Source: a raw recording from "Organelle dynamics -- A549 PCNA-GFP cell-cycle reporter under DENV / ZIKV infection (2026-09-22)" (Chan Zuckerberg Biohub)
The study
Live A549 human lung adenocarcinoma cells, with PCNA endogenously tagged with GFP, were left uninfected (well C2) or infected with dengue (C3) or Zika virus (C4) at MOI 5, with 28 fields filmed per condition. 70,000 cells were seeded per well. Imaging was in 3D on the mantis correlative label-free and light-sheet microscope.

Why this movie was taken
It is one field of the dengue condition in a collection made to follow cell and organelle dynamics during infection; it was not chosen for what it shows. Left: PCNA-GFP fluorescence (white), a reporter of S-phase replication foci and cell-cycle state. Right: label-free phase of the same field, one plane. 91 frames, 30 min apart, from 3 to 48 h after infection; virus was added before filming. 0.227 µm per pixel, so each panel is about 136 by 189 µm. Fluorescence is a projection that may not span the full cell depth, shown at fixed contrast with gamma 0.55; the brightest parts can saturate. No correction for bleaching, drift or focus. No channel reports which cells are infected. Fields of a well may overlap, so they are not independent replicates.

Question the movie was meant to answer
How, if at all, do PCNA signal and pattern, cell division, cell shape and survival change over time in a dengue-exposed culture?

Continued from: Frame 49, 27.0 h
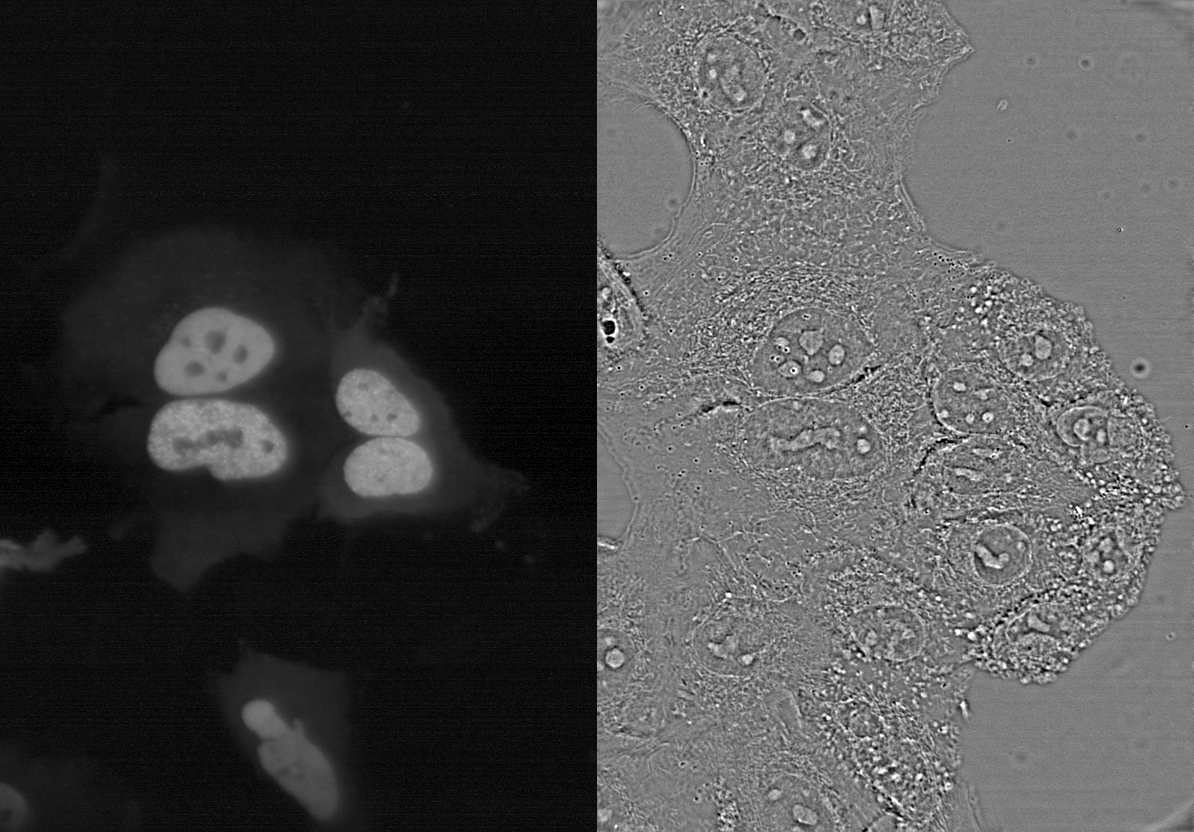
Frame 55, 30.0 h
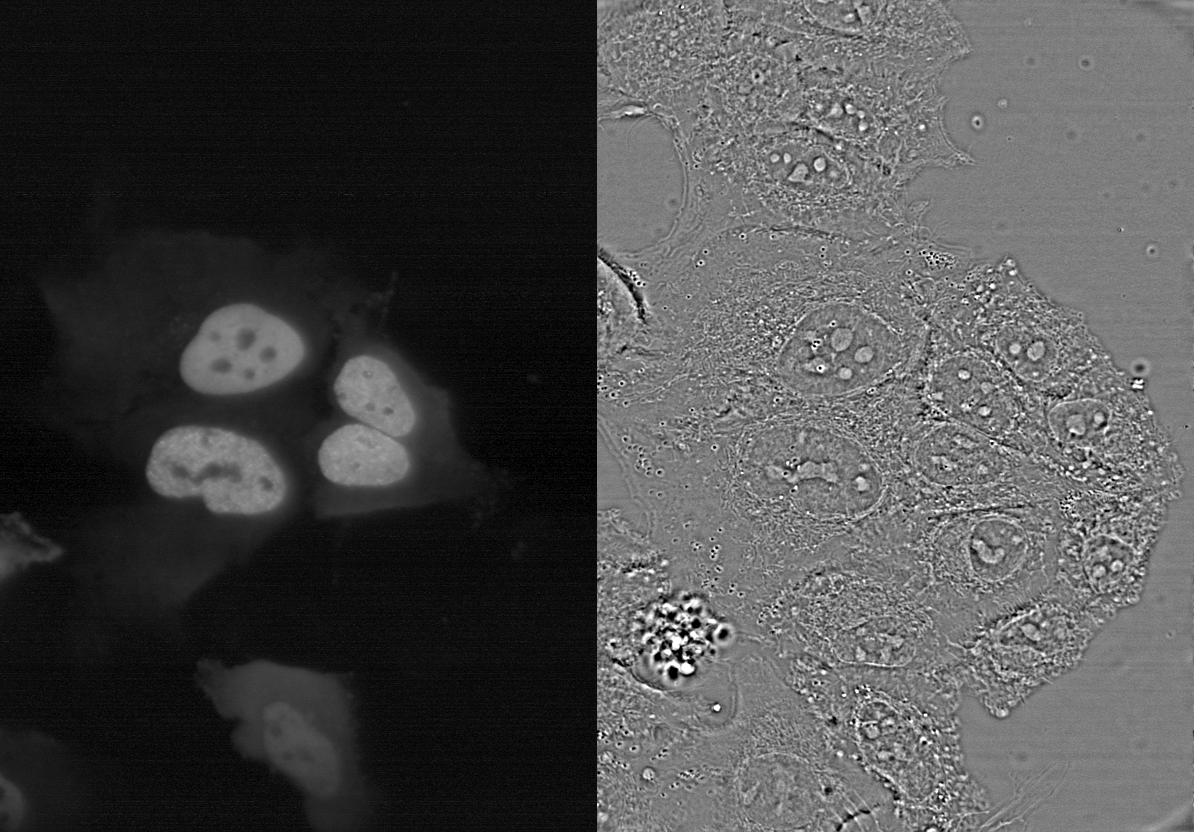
The culture now shows its first clear death while division continues. A reporter-dim cell in the lower island, still flat with clear nucleoli at 27.0 h, has collapsed into a cluster of blebs by 27.5 h and stays collapsed. It was born at the 6.5 h division; its sister, lying beside it, rounds up at 29.5 h and has flattened by 30.0 h, probably after dividing. Sisters exposed alike thus meet opposite fates about 21 to 23 h after birth. The fast collapse suggests apoptosis, but one death cannot be tied to dengue.

In the upper island, a cell loses its distinct nucleoli by 28.0 h, reaches apparent anaphase at 28.5 h and is flattening as two by 29.0 h. Its neighbour is in apparent metaphase at 29.5 h and is respreading at 30.0 h. If these descend from the pair that rounded at 4.5 and 5.5 h, their cycles took about 24 h, unremarkable for A549.

The elongated lower cell's nuclear hernia probably ruptures: at 28.5 h the PCNA-bright bleb has shrunk and dimmed, and it is gone by 29.0 h. Nuclear PCNA falls from nearly four times the cytoplasmic level to about 1.5 times. The cell stays spread and its nucleus distinct, arguing against mitosis.

The lobed nucleus keeps its granular PCNA, and the central pair stays faintly granular.

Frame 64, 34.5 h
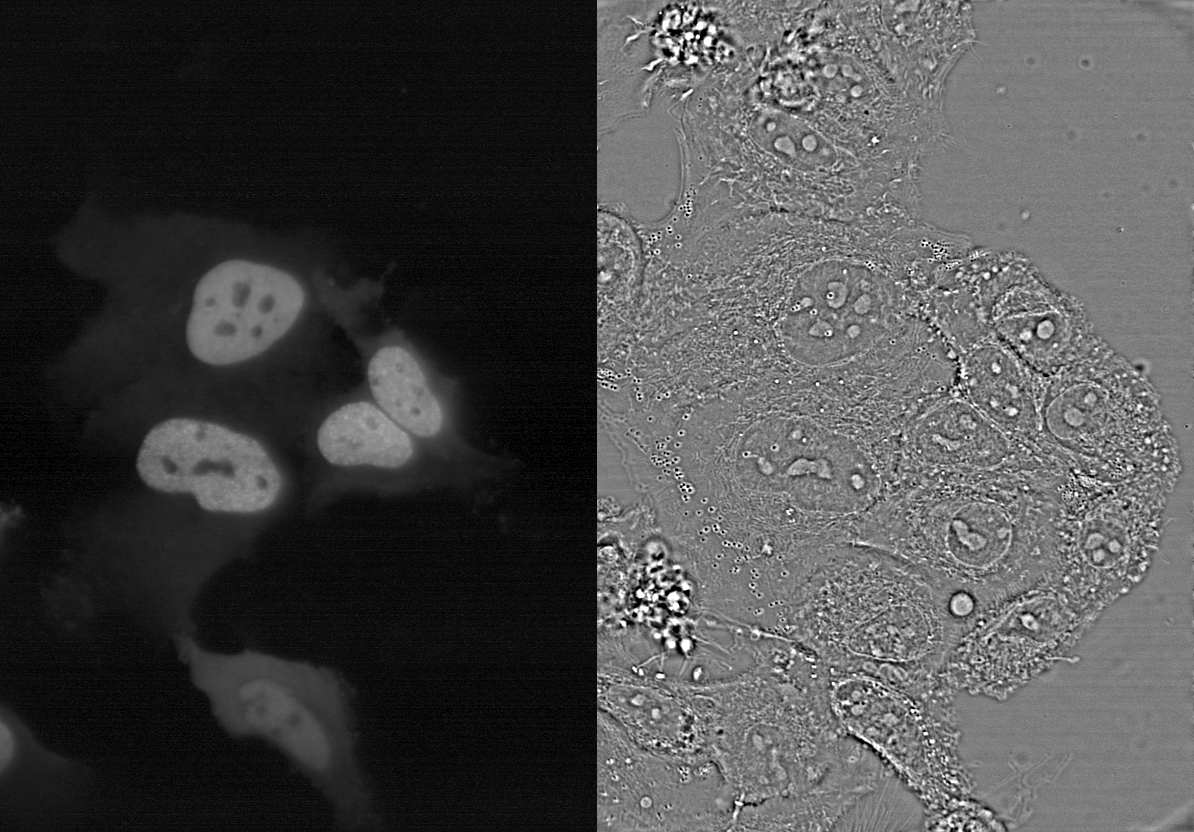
Death now claims both daughters of a recent division in the upper island, while cells elsewhere keep cycling. The cell in metaphase at 29.5 h gave two flat, reporter-dim daughters with distinct nucleoli by 31 to 32 h. One has contracted by 33.0 h, and by 34.0 h its sister is a cluster of blebs too, held by retraction fibres at 34.5 h. This looks apoptotic. Dying within about an hour of each other, 3.5 to 4.5 h after birth, they probably inherited the same injury, perhaps from mitosis itself or from a mother already infected or damaged. The daughters of the neighbouring division remain flat and intact. Three deaths since 27.5 h would fit late dengue injury, but crowding, stress or imaging could also contribute, and infection is unmarked.

At the lower edge, a cell rounds on retraction fibres at 31.0 to 32.0 h and is flattening by 33.0 h, probably after mitosis, though no daughters are clearly resolved.

The lobed nucleus still holds foci 14 h after they appeared, now slightly fainter, so replication is probably continuing slowly. The central pair stays granular, and the large neighbour remains smooth after 31.5 h. In the lower cell, much PCNA remains cytoplasmic, suggesting that its nuclear envelope has resealed, or its import recovered, only partly.

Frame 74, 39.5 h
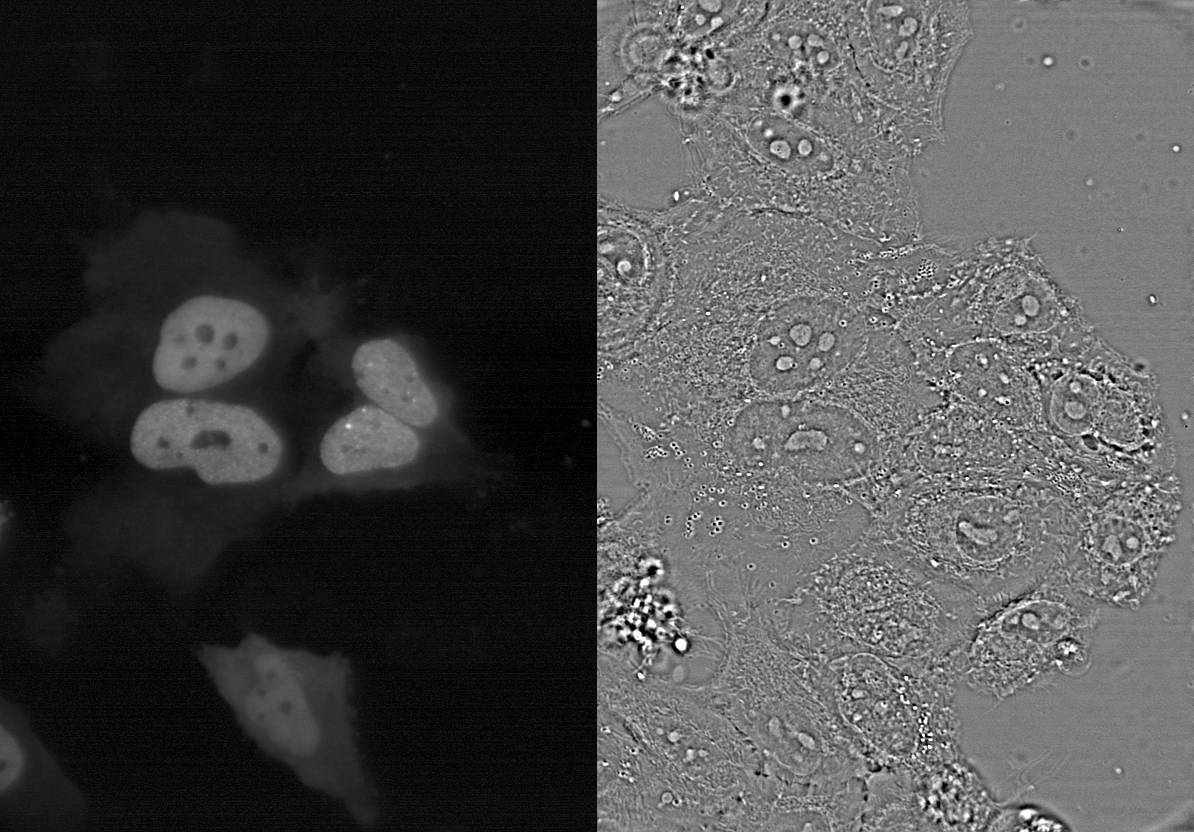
The central pair's PCNA is concentrating into a few persistent spots instead of clearing as the cells finish replication. In the rounder nucleus, a small spot at 35.5 h gives way to a distinct bright focus by 38.0 h that persists at 39.5 h; the oval nucleus gains weaker spots. PCNA may be gathering at late-replicating heterochromatin or at stalled or damaged DNA. These cells entered S phase about 29 to 31 h ago without dividing, so arrest in late S or G2 is increasingly likely. The lobed nucleus is still finely granular 19 h after its foci appeared, and its neighbour stays smooth.

In the lower cell, nuclear PCNA is about 1.7 times the cytoplasmic level, slightly above the 1.4 of a few hours earlier. The loss of nuclear retention has therefore stopped and may be partly reversing. This cell had a similar ratio at 3 h, so a return to a G1-like distribution is another possible reading.

In the upper island, the dead cells break down into smaller remnants. At the central island's outer edge, dark gaps or vacuole-like spaces outline one reporter-dim cell from 38.5 to 39.5 h, while its nucleus and nucleoli stay intact. Its margin may be pulling away from its neighbours, or vesicles may be swelling there; neither is specific to dengue. No division is evident.

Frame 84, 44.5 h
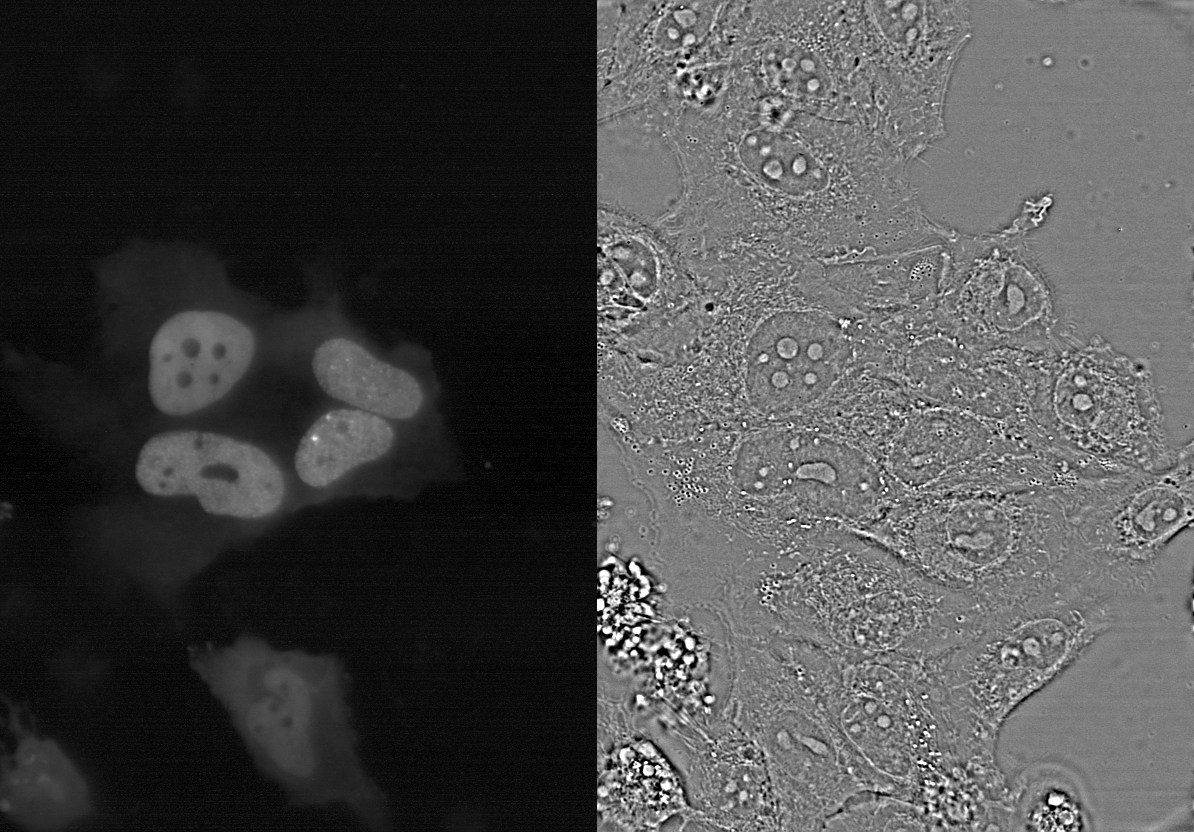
Death has now reached a PCNA-labelled cell. At the lower edge of the culture, the labelled neighbour of the elongated cell still has a smooth, distinct nucleus at 41.5 h and has collapsed into bright blebs by 42.0 h, then loses much of its signal by 43.5 h. It showed no replication foci in the frames that captured its nucleus. The speed and blebbing suggest apoptosis, with the later fading probably protein leaking as membranes fail. A second blebbing body lies beside the older corpse of the lower island from 40.5 h, though it may have drifted in. Late deaths fit dengue injury but do not prove it.

The surviving labelled cells look stuck rather than dying. The rounder nucleus of the central pair keeps its bright PCNA focus for over 6 h and shows weaker spots at its rim, favouring clamps held at unfinished or damaged DNA. The lobed nucleus is still granular after 24 h. The lower cell's nucleus is creased and holds PCNA at only about 1.5 to 2 times the cytoplasmic level, yet the cell stays spread.

The dark gaps around the outer-edge cell have closed by 40.0 h, so that change was reversible. No division is clearly resolved.

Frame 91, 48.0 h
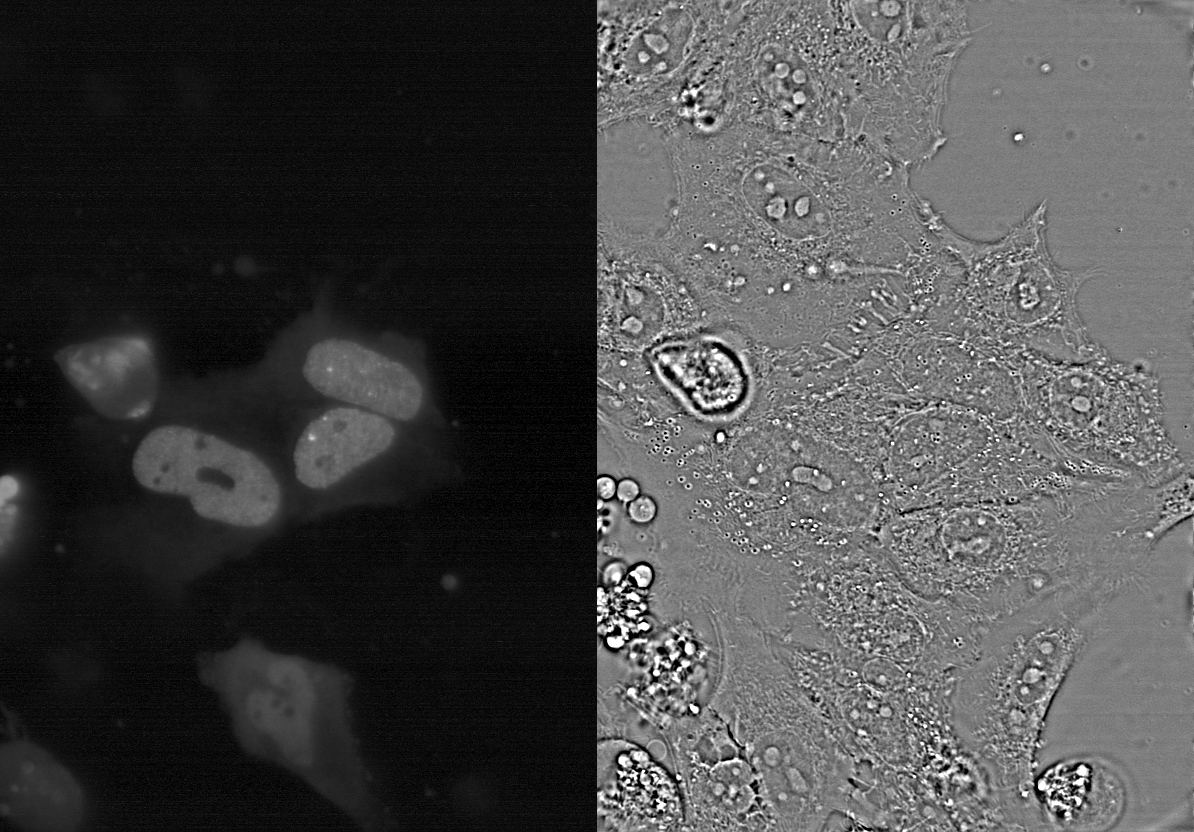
The cell with the large, always-smooth nucleus dies, apparently by apoptosis. Still spread at 45.0 h, by 45.5 h it has contracted into a densely blebbing body on retraction fibres, and its shrunken nucleus looks brighter, probably because PCNA is concentrated as the nucleus condenses. By 46.0 h PCNA lies in irregular clumps, consistent with nuclear breakup, and from 47.0 h the remains are a compact body. This cell showed no replication foci or mitosis in 42 h, so it died without visible S-phase entry. The lobed-nucleus neighbour stays spread and intact, confirming that they were separate cells.

PCNA-bright blebs also appear at the culture's edge from 45.5 h, probably from another dying labelled cell, though its earlier state was outside the field. The central pair stays undivided with small persistent PCNA spots, and the lobed nucleus remains faintly granular. The lower cell still retains little nuclear PCNA.

Early division thus gives way to stalled cycles and late death, a pattern compatible with dengue injury but unproven without infection labelling or the uninfected well.

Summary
PCNA clamps DNA polymerases to chromatin, so nuclear foci report replication. At 3 h, labelled nuclei are smooth and cells well spread. Foci appear in the lower elongated cell at 4.0 h, in the small central pair at 8.5 and 10.5 h, and in the lobed nucleus at 20.5 h. Their changing patterns suggest successive origins firing. The elongated cell loses its foci by 19.0 h; it then fills with coarse granules, and its nucleus probably herniates and ruptures at about 28.5 h, after which it retains PCNA poorly. The central pair lose most focus contrast by 17.5 to 18.5 h, but faint granules, and later bright spots, remain to 48 h. The lobed nucleus also stays granular, so replication was probably slow or never finished cleanly.

Reporter-dim cells divide at about 5 to 6.5 h, 20 to 21.5 h and 28.5 to 30 h, with a probable division at 31 to 33 h. Apoptosis-like collapse begins at 27.5 h, takes both daughters of a 29.5 h mitosis at 33 to 34 h, reaches a labelled cell at 42.0 h, and kills the always-smooth large cell from 45.5 h.

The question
The movie answers this partly. It clearly shows PCNA moving from smooth to focal (3 to 12 h, and 20.5 to 22 h), then to lingering granules and spots (34.5 to 48 h). Division continues past 28 h but is not clearly resolved after 33 h. Cells mostly stay spread, with ruffling and changing contacts, until some contract and bleb; deaths are seen only from 27.5 h. Overall dimming of PCNA cannot be read as protein loss, because bleaching is uncorrected. The movie does not show that dengue caused any of this: infection is unmarked, the cells are few, and crowding or light stress could contribute. In one uninfected field checked for comparison, two labelled cells divided roughly 6 to 12 h after their foci cleared, so the tag and imaging do not by themselves block division; all fields would need counting.

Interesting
1. Four labelled cells showed foci, yet none was seen to divide, although the central pair lost most focus contrast some 29 h before the end. In the uninfected field, one labelled cell held foci for at least 15 h and still divided, so a long S phase alone is not the sign. Uninfected nuclei also became as smooth after S phase as in G1, whereas the central pair stayed nearly twice as granular as a smooth neighbour. Incomplete replication or a G2 arrest is likely; the cause is unknown. Compare time from focus loss to mitosis in both wells, then stain for EdU, γH2AX and viral antigen.

2. One cell survived about 20 h with nuclear PCNA only 1.3 to 2 times the cytoplasmic level after its apparent hernia burst, down from about four. Lasting envelope or import damage is likely, though the cell had a similar ratio at 3 h, before S phase. In Huh7 cells, dengue infection reduces Nup153, Nup98 and Nup62, with evidence for the viral protease (PMC7354628), but a mechanical rupture alone could suffice. Test with an NLS reporter, lamin and nucleoporin staining, and a viral marker.

3. Sister cells shared or split their fate. Both daughters of the 29.5 h mitosis collapsed 3.5 to 4.5 h after birth, whereas of the sisters born at 6.5 h one died at 27.5 h and the other rounded up, probably to divide, at 29.5 h. I am confident of these lineages and unsure of the cause; inherited damage or infection and faulty mitosis are both possible. Test by tracking death by time since mitosis in both wells, then staining the same cells for viral antigen and cleaved caspase-3.

